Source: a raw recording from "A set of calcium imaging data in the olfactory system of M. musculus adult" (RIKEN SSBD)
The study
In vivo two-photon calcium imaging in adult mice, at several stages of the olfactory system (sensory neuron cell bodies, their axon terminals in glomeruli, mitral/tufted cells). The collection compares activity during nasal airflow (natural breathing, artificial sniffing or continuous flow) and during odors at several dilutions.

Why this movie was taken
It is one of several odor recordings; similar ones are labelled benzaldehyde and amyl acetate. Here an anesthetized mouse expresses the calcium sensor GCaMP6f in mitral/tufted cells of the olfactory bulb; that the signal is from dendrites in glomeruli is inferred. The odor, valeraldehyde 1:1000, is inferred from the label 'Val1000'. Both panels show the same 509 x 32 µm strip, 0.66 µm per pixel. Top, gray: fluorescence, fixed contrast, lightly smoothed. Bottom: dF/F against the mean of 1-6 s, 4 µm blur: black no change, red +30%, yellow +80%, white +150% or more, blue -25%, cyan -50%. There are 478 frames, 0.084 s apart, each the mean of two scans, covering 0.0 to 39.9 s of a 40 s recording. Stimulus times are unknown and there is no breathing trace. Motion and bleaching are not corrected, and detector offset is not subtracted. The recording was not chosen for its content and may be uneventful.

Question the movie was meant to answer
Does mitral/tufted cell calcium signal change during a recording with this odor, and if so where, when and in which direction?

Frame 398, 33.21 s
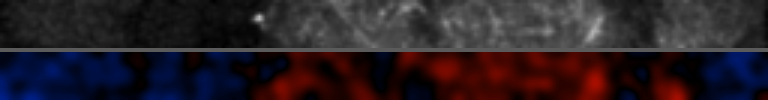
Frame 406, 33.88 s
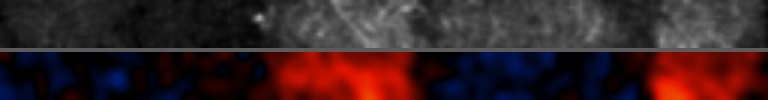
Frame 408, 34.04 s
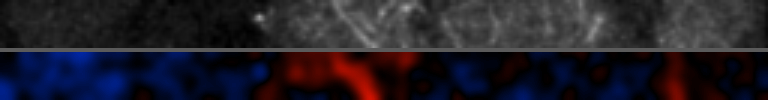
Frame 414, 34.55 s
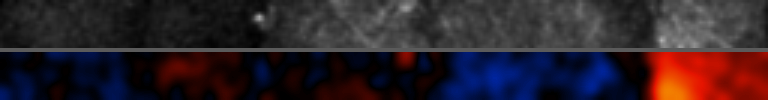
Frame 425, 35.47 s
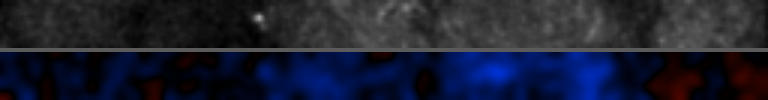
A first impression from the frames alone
One strongly driven glomerulus stays more active for at least 9 s after the odor-like response, most of all in one corner. Seen: from about 30.4 s (after near-baseline or low values at 28.2-29.6 s) the far-end tufts burst on many breaths to 15-33%. The peak at 37.64-37.73 s averages about 33%, with 60-70% in the corner; almost all bursts before 15.9 s were smaller. The corner is above baseline in nearly every late sheet frame, even when the rest of the tuft is near baseline (33.04, 34.13, 37.56, 39.90 s). It is also the part that stayed highest during the response. The other glomeruli return to their earlier range, apart from a single strong burst in the domain that began low. Inference: this could be activity-dependent potentiation of sensory input or of one cell's dendrite, residual odor on a high-affinity receptor, or a change in airflow or anesthesia that this receptor type senses. The gap of about 4 s between the end of the response and the enhanced bursts fits slow washout poorly.

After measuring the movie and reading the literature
Part of one glomerulus stays active after odor
In one recording of one mouse, a glomerulus (a smell-processing unit) fell back towards rest after what looks like an odor response, then for the last 9-10 seconds gave larger calcium pulses at the presumed breathing rhythm, most of all in one corner, while the three neighbouring units that had also responded ended near their earlier levels.

The tests that would decide the cause, repeat valeraldehyde trials, blanks, nasal flow and imaging of the sensory terminals, cannot be run on this dataset. What follows is one tuft in one trial of one mouse, and the effect is absent from both other movies.

The strip crosses five glomerular territories of mitral/tufted dendrites, pulsing at about 2.9 Hz, presumably with breathing. From about 16 to 26 s four of them brighten, presumably during valeraldehyde. The tuft at the far right end then falls close to rest at 27-30 s, and from 30.4 s pulses strongly until the movie ends.

The pixels support this. In the corner beside the dark gap the mean stays at +29 to +36%, with no decay resolved, and 8 of 8 late blocks exceed all 13 early ones. No comparable stretch occurs before the odor in any of three movies, about 47 s in all. Pulses per breath cycle grow 2.5-fold in the corner and 1.6-fold in the rest of the tuft, but 0.94-1.13-fold in the four other glomeruli, at an unchanged rhythm. Choosing pixels only by their late odor response gives the same picture. Drift, late clipping and repeated frames are excluded; averaging acts alike before and after.

Two results narrow the first reader's account. The whole tuft is affected, even its least responsive quarter. And the corner's excess over the rest never disappeared: it was already 0.18 in the quiet gap and 0.29 later. The dip and return belongs to the tuft; the corner preference simply continues from the response.

The effect is not a general result of strong drive. Amyl acetate excited the tuft, with another internal pattern, and left pulses unchanged (ratio 1.01); benzaldehyde did not excite it and none followed. Other glomeruli show after-activity after those odors, with other time courses.

The cause is untested. I favour, at about 0.38, breath-entrained after-activity of output cells, because odor-triggered long bursts of this kind are described in rat mitral cells (PMC4254087). Residual odor, masked at first by inhibition, is close behind at 0.28: the pattern fits, a neighbour is deeply depressed at that time, and a moderate decay is within error. A gain change of input is possible, but amyl acetate left none and prolonged odor is reported to lower later odor responses. Coincidence cannot be excluded with one trial.

The source paper could not be read, nor the probably closest papers on persistent discharge. What may be new is small: the graded location within one tuft, and a difference between two odors that both drove it.

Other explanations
1. Residual odor or slow washout, its early part masked by post-odor inhibition: about 0.28. For: late map equals odor map; corner excess continues through the gap; whole tuft involved. Against: no decay resolved from 30 to 40 s, though the interval is wide. Phase evidence is mixed and weak: relative to B the corner moves from 0.04 rad before to 0.30-0.43 during odor and -0.44 to -0.16 late, away from the odor phase; relative to C and D it is 1.1-1.7 during odor and 0.2-0.8 late, near the pre values of 0.4-0.7; but all reference glomeruli were odor-driven and B was recovering. The reader's argument that the gap fits washout poorly is not strong.
2. Activity-dependent gain of sensory input or local circuit: about 0.17. For: pulse gain rises across the tuft at unchanged rhythm. Against: none after amyl acetate (ratio 1.01); after 30 s odor, later odor responses are reported to fall through reduced peripheral input (PMC4585128; different test and time scale).
3. Spontaneous change coinciding with the odor: about 0.11. Against: nothing like it in about 47 s of pre-odor recording over three movies. For: spontaneous mitral bursts can be separated by more than 100 s, so 47 s is a short control, and there is one trial.
4. General sniff-depth or anesthesia change: about 0.04. Against: A-D ratios 0.94-1.13. A change felt only by this receptor cannot be excluded without flow.
5. Focus, motion, clipping, averaging or display: about 0.01. See rejected tests.

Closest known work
PMC4254087 (opened at passages; nearest opened): urethane-anesthetized rats, single mitral cells with long bursts, often >100 s, mostly entrained to respiration; odor often but erratically starts one. Same: breath-locked activity outlasting odor, differing between cells. Differs: rat, spikes rather than dendritic calcium, no subglomerular location. Left as new: the location within a mouse glomerular tuft, graded from corner to rest, and the contrast between two odors that both drove the tuft, once each.
PMC8059884 (opened at passages): glutamate onto mitral/tufted dendrites can return slowly after odor offset, differing by odor and glomerulus. Differs: slow decline, glutamate, 2 s odor. Its reference list names Matsumoto 2009 (odor-induced persistent discharge of mitral cells, mouse) and Patterson 2013 (odor afterimage): titles only, probably closer than anything I opened. PMC3761593 was requested but is not in the collection.
PMC4585128 (opened at passages): prolonged odor lowers later odor responses for minutes; opposite direction, different test.
PMC3610170 (opened at passages): sniff bursts in awake mice can mimic offset responses; here rhythm and other glomeruli do not change.
PMC5890244 (abstract only): sister cells of one glomerulus respond differently to odors.

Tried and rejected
Focus drift or motion: shift 0.15 display px; late map follows the odor map, not resting anatomy.
Clipping: corner clipped in 0% of pixels before and late, 7.4% during the response, which slightly flattens the odor map; 0% black.
Repeated frames: none identical. Averaging two scans and light smoothing can blunt pulses but apply alike before and after. The 40 s excerpt can hide a slow cycle and cuts off the end. The narrow strip shows only part of each glomerulus.
Corner chosen after the fact: selecting pixels by 23-26 s response alone gives the same result.
Corner on rest of tuft: slope 0.86 and intercept -0.01 before, 1.34 and +0.23 late; Bz 0.90/-0.01 and 0.88/-0.02.
Field mismatch between movies: pre-odor corner/tuft brightness 1.20, 1.20, 1.19.

Against my reading: corner excess 0.18 already in the gap; bottom quartile of tuft also up 1.64-fold; only 45% of tuft tiles meet the strict late criterion; across strongly driven tiles odor size and late signal correlate negatively in all three movies (-0.45, -0.60, -0.65), so strong drive does not predict after-activity, although low-baseline B weighs on this. The Bz strand in C (pulse ratio 1.46) looked like a parallel, but its late pulses are near antiphase to B (2.8-3.0 rad, -0.7 before), so I no longer count it. Block p values assume exchangeable blocks in one trial. Trial order unknown.

